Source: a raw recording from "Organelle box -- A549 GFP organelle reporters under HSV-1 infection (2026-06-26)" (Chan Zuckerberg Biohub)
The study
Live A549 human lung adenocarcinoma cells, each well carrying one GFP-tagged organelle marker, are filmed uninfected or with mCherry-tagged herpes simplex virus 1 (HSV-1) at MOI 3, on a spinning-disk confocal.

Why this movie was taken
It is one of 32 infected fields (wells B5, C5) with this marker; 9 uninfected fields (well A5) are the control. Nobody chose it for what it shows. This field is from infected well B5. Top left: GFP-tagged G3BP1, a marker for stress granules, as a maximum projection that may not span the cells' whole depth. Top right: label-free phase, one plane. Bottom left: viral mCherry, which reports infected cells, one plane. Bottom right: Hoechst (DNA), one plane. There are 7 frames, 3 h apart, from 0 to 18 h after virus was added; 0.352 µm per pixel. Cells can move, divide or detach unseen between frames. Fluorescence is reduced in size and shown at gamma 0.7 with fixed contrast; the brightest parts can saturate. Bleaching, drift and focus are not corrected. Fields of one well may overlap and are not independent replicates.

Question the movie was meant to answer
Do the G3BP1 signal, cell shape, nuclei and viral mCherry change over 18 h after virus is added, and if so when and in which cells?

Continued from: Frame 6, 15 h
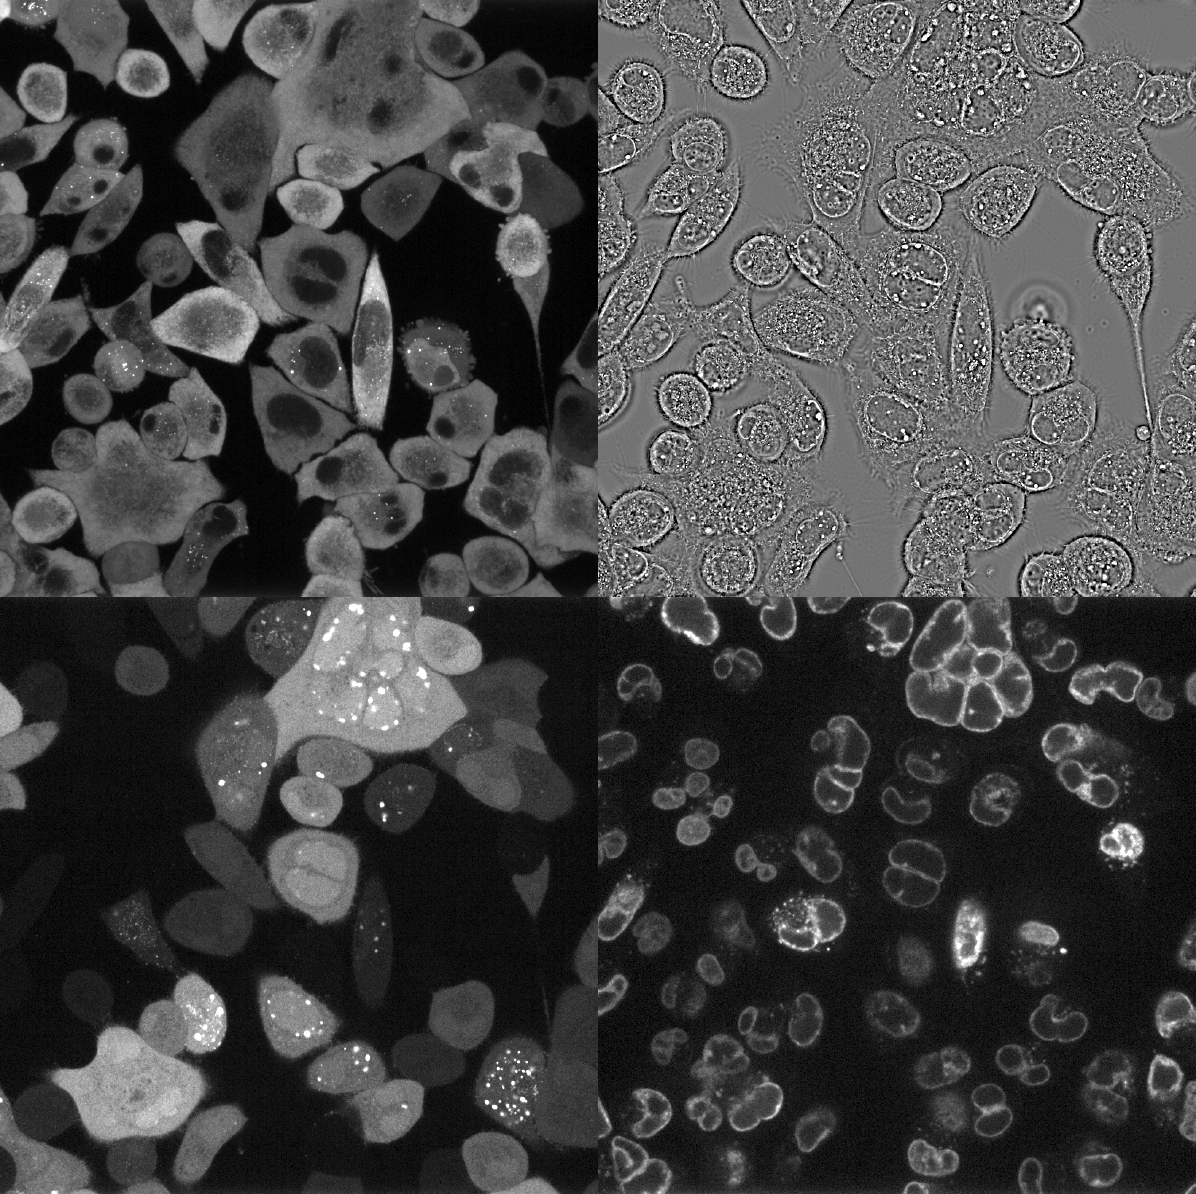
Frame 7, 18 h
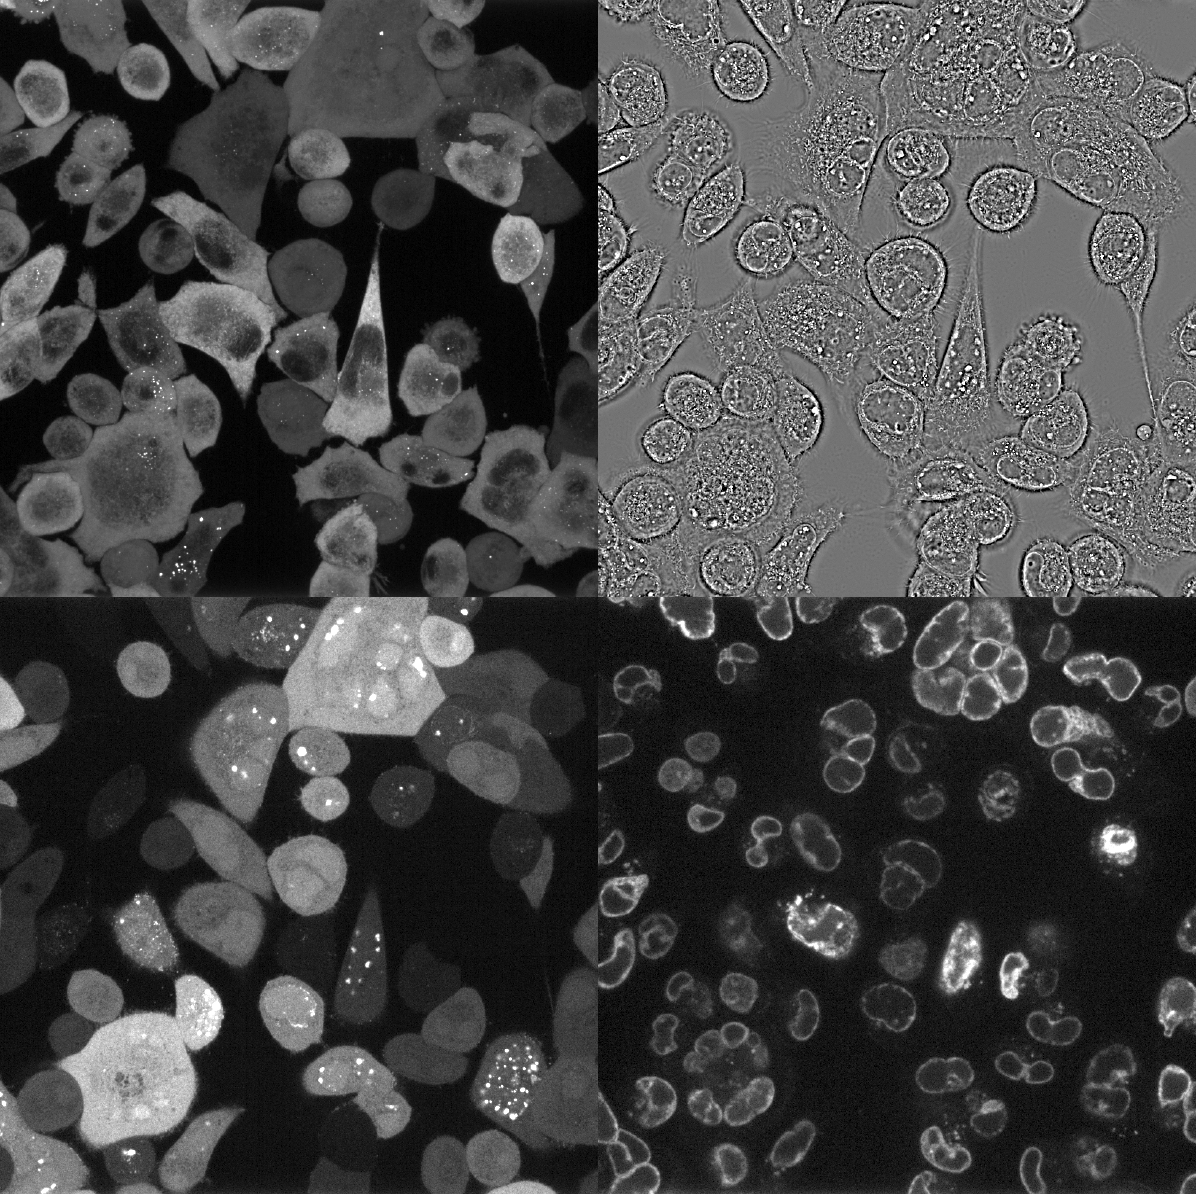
Strong viral expression now coincides with a marked fall in G3BP1 signal. The fused cell, the hexagonal cell and the strong expresser below the triangular cell all lose about 35–50% of their G3BP1 signal since 15 h, and their nuclei no longer stand out dark. The hexagonal cell dims even though it rounds up, which should thicken its projection. Weakly expressing neighbours stay bright, and uninfected fields barely change over the same interval, so uniform bleaching is unlikely. Viral host shutoff with protein turnover, or leakage through failing membranes, could explain it. The evened-out nuclei might reflect G3BP1 entry or overlying cytoplasm.

The broad, bright-Hoechst cell and spindle cell gain mCherry without regaining obvious granules, favouring early viral suppression. Yet the star-shaped cell, with nuclei clustered, gains a patch of G3BP1 specks, and the cell below it keeps bright granules. Restraint is therefore incomplete even late.

Adhesion keeps remodelling: the fused cell's lower border retracts, while the spindle cell widens at one end. The two overlapping cells separate. The smoother one holds a compact bright nucleus and is now faintly mCherry-positive, while the blebbing one remains attached and mCherry-negative, so neither infection nor death is established for it.

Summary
These A549 cells show HSV-1 taking over nuclei asynchronously, while G3BP1 registers a patchy, often temporary stress response. At 0–3 h the sheet is nearly confluent, G3BP1 is mostly diffuse and no mCherry is visible, although entry may already have occurred. By 6 h a multinucleated cell, probably formed by fusion, expresses mCherry, and a few others do so barely. Some nuclei have chromatin at the rim, as when viral replication compartments expand (PMC5378911). G3BP1 granules form in other cells without clear mCherry, while many cells round up and the sheet opens.

From 9 to 15 h, mCherry and hollowed nuclei become widespread. Granules persist or appear in some cells, but largely clear by 12 h from three that show mCherry by 15 h, at least faintly. In one of these, chromatin voids appear as the granules clear and before mCherry. HSV-1 proteins restrain PKR–eIF2α signalling in other work (PMC6821131). Early restraint fits this order, but stress recovery is not excluded. By 18 h several strong expressers have lost a third to half of their 15 h G3BP1 signal, while a few mCherry-positive cells contain granules. Many rounded cells remain attached, and some respread, so rounding alone is not death.

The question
Partly answered. All four readouts change. Shape changes begin by 3 h and are marked by 6–9 h: cell-free area rises from 8% at 3 h to 31% at 9 h, then levels off. mCherry is clear at 6 h in one fused cell and barely detectable in about four others; it covers about half the cell area at 12 h and four-fifths at 18 h. Hollowed nuclei appear at 6 h and are common by 12–15 h, but lobed nuclei were present at 0 h. Granules appear at 6 h, mainly in cells without clear mCherry, and later also in some expressers. G3BP1 dims strongly in several expressers at 18 h.

Two uninfected fields show no mCherry, no sheet opening, no comparable widespread chromatin rims and almost no granule-filled cells over 18 h, and their G3BP1 dims little. Three infected fields from two wells share the broad sequence, with granule-filled cells rising at 6–9 h. The changes are therefore associated with infection, but the uninfected fields began much sparser and come from one well. In single cells the cause stays unresolved, because mCherry lags infection and 3 h gaps hide events.

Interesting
1. mCherry is a late and incomplete sign of infection. Three of the brightest-Hoechst cells (the broad cell and two spindle cells) form granules by 6–9 h, largely lose them by 12 h and are only faintly positive at 15 h, yet their nuclei become hollowed. A granule-filled edge cell has rim chromatin from 9 h, clears most granules by 15 h and never brightens. Granule loss may therefore mark viral control before the reporter does. DNA-bound dye might also lower reporter output. Confidence is moderate with four cells; stain for ICP4, ICP8 and phospho-eIF2α, and vary dye dose.

2. G3BP1 loss does not simply follow mCherry level. The star-shaped cell has more mCherry than the fused or hexagonal cells at 18 h, yet loses only about 10–20% of its G3BP1 signal from 15 to 18 h, against about 40% or more in those two. Protein turnover, host shutoff or leakage could differ between cells. The difference is clear, the cause uncertain; test with a vhs mutant, a proteasome inhibitor and a membrane-integrity dye.

3. The apparent syncytium forms by 6 h with its nuclei already grouped, and by 9 h they abut. Swelling and crowding could explain this; motor-driven gathering is possible but less secure, since HSV-1 ICP0 dismantles microtubules in other work (PMC2882321). Fusion itself happened between frames. Image every few minutes with mixed cytoplasmic labels, blocking gB or dynein.

